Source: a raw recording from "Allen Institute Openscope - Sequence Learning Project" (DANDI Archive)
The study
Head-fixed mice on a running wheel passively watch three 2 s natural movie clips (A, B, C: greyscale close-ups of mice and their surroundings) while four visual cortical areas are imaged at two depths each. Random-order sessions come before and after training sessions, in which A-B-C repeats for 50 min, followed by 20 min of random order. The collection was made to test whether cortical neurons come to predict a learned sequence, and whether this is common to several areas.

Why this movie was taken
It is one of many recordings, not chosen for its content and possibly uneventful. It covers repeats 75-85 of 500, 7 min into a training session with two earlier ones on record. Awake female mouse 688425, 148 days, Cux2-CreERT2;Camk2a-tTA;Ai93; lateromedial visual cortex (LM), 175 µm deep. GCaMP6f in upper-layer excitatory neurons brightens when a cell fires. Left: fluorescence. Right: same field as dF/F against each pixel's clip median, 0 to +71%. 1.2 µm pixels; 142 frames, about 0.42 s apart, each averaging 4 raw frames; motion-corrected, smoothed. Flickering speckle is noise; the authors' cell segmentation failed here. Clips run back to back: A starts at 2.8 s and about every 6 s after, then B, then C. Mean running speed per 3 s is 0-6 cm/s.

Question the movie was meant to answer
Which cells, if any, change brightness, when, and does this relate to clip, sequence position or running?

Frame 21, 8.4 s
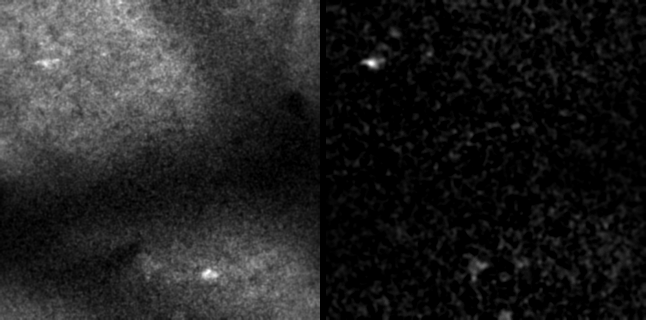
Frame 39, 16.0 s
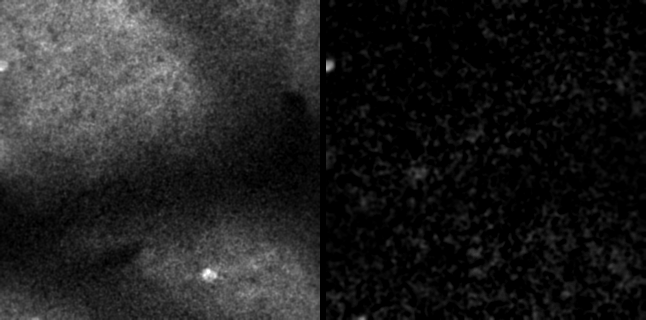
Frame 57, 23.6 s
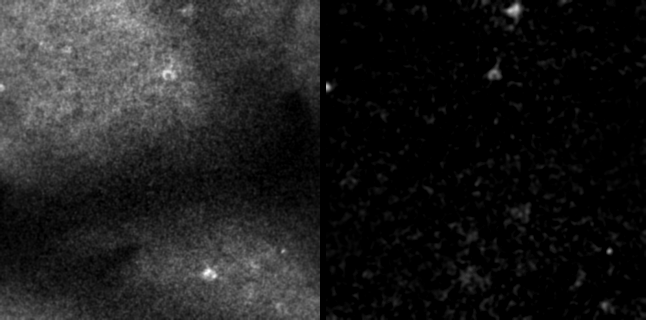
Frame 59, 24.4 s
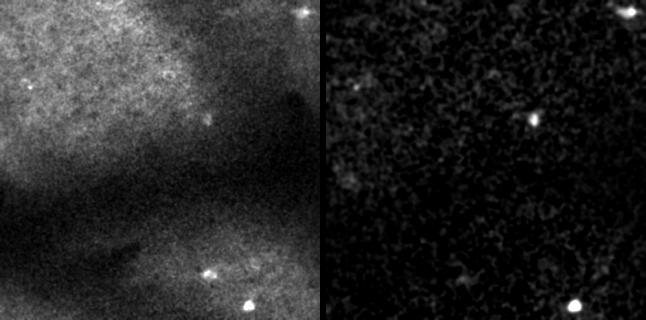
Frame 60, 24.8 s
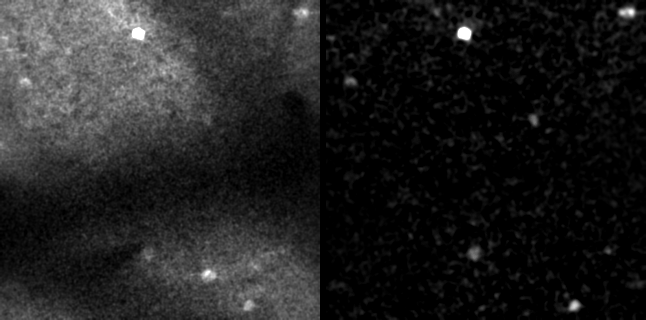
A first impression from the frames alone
Two early-A ensembles trade places, starting with a mixed repeat at about 27 s. Frames: the far-edge group leads the first four A clips, a mixture appears at 27.3 s, the near-left-edge pair then leads at 33.2, 45.4 and 50.9 s, and the far-edge group returns at 39.1 and 57.2 s. When one is saturating the other is near baseline. The sequence looks less like regular alternation than a stable state that becomes bistable. Inference: local competition, gaze shifting different image parts onto the receptive fields, or a change of internal state. The pair was chosen after seeing the data, so chance selection inflates the exclusivity.

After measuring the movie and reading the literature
Two cell pairs swap on identical film repeats
In one minute of recording from one mouse's visual cortex, one pair of cells fired at the start of a two-second film clip on six of ten showings and another pair on three, with one mixed showing; why they swap (perhaps where the eye was pointing) was not tested.

What would decide the cause could not be run: there is no eye or pupil trace, and only 10 of 500 repeats. What follows is an observation on four cells, one mouse, one minute.

Clip A was shown ten times after C. On six, a process-bearing cell (P) and a far-edge cell (E) fire early in A; on three, two cells near the left edge (N, N2) do; one repeat, at 26.9 s, is mixed. P and N are never both active (0 of 10). Amplitudes correlate at 0.96 and 0.89 within pairs and about -0.8 between them, with or without ring subtraction. Motion, focus and brightness are clean. Frame averaging cannot produce silence in one cell and firing in another.

The pairs were chosen after seeing the data, so I searched all reliable cells for the most exclusive foursome, in real and scrambled data. No scramble matched the real value (0 of 300 twice; 0 of 400). Results that weaken this: with each cell's slow drift removed the search gives p=0.005-0.0075 (linear) and up to 0.0275 (quadratic); yes/no counts alone give p=0.005 to 0.12; N2 responds on one P/E repeat; P/E is graded, so bistability is not shown. I also withdraw a wider claim: cells beyond the chosen four followed the state at p=0.010, but that rests on one cell, (259,75). Without it p=0.066, and that cell also fires on one P/E repeat.

N and (259,75) tend to start near or before A onset, while P/E mostly rise 0.1-0.5 s after. With 0.42 s frames, and N starting late on the mixed repeat, this is only a hint that the choice is made around the C-to-A cut. N is silent on all six P/E repeats whether E is weak or strong, which does not favour P/E suppressing it.

My preferred inference, at about 45%, is gaze. Four changes of leader in a minute is compatible with 3.1 saccades per minute in head-fixed mice. Against it, B and C responses do not follow the state. Internal state, chance plus drift, and competition remain. Running does not explain it.

Of four other movies, two had enough cells; neither showed strong opposing pairs above chance, though one (V1) had a wider spread of correlations than chance.

The record does not report this. The nearest paper opened, PMC7018721, already shows that different V1 cells carry the same image on different trials; shared gain changes of movie episodes and behavioural effects are also known. What is left is a small, clean example in LM of two opposed pairs. Eye position and pupil against these cells over all 500 repeats would settle it.

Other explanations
Internal state (arousal, attention, expectation at the C-A junction), about 25%. For: N's group may lead A onset. Against: running does not differ (r=-0.02, 3 s means only); a global gain change would not raise one pair while silencing the other; no effect in B or C. Pupil untested.
Chance plus slow drift of unreliable cells, about 17%. For: 10 repeats, pair chosen afterwards, search p weakens to 0.005-0.0275 after detrending, yes/no counts give p=0.005-0.12. Against: no shuffle matched the undetrended value, and N goes on/off/on/on/off (50.9 to 56.9 s included), which is not a drift.
Local competition, about 10%. For: r about -0.8. Against: N is silent (below 2.1 MAD) on all 6 P/E repeats whether E is weak or strong (9.8-34 MAD), and N's group tends to start first, so P/E is unlikely to silence it. N silencing P/E is untested; needs perturbation.
Motion, focus or display artefact, under 3%. E and N2 are cut by the image edge, but P and N are interior and still never co-active (0 of 10).

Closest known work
Nearest: PMC7018721 (opened in part), mouse V1: cells with overlapping receptive fields are active on different trials of the same natural image while the image stays decodable; in awake mice only data with a still eye were used. Same: different cells carry an identical stimulus on different trials. Left as new here: in LM, two pairs that are each tightly correlated and oppose each other, at one moment of a repeated movie, in one minute of one mouse.
PMC8397750 (opened in part): V1 natural movie episodes with stable timing and variable gain, shared trial factors. Differs: emphasis on weeks; no opposing pairs in the passages read.
PMC9534749 (opened in part): saccade rate and size in head-fixed mice. Does not test movie repeats in the passages read.
PMC9481246 (opened in part): behavioural state accounts for part of the change between movie repeats. Differs: population similarity.
PMC13738441 (abstract only): marmoset fixational eye movements account for nearly all shared variability beyond the average. Differs: species, flashed images.
PMC12685297 (opened in part): auditory cortex; stimulating co-tuned cells reduces activity of other co-tuned cells. Nearest to the competition rival.
PMC10849505 (opened in part): sequence-trained V1; anticipatory-looking ramping was already present at baseline.
PMC7012453 (opened in part): coupling predicts single-trial L2/3 activity, sufficiently from positive correlations.

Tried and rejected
Motion, focus, duplicates, brightness: clean. Running: r=-0.02. Persistence into B and C: not detected. Spread to other cells: withdrawn, p=0.066 without (259,75); late A, with 7 cells, gave p=0.046, uncorrected for six windows. "Stable then bistable": not testable with ten repeats and graded amplitudes. ROI set with 5 px spacing could count a cell twice; repeated at 12 px. Ring subtraction as the source: excluded. One analysis stopped on a missing file; redone in a check.
Processing: averaging 4 raw frames blurs timing (0.42 s) and could create the apparent pre-onset start, but cannot make one cell fire and another stay silent on chosen repeats. Median baseline and display clipping (N) limit amplitude, not on/off. Motion correction was the authors' own. The one-minute excerpt can exaggerate exclusivity: it is the main limitation.

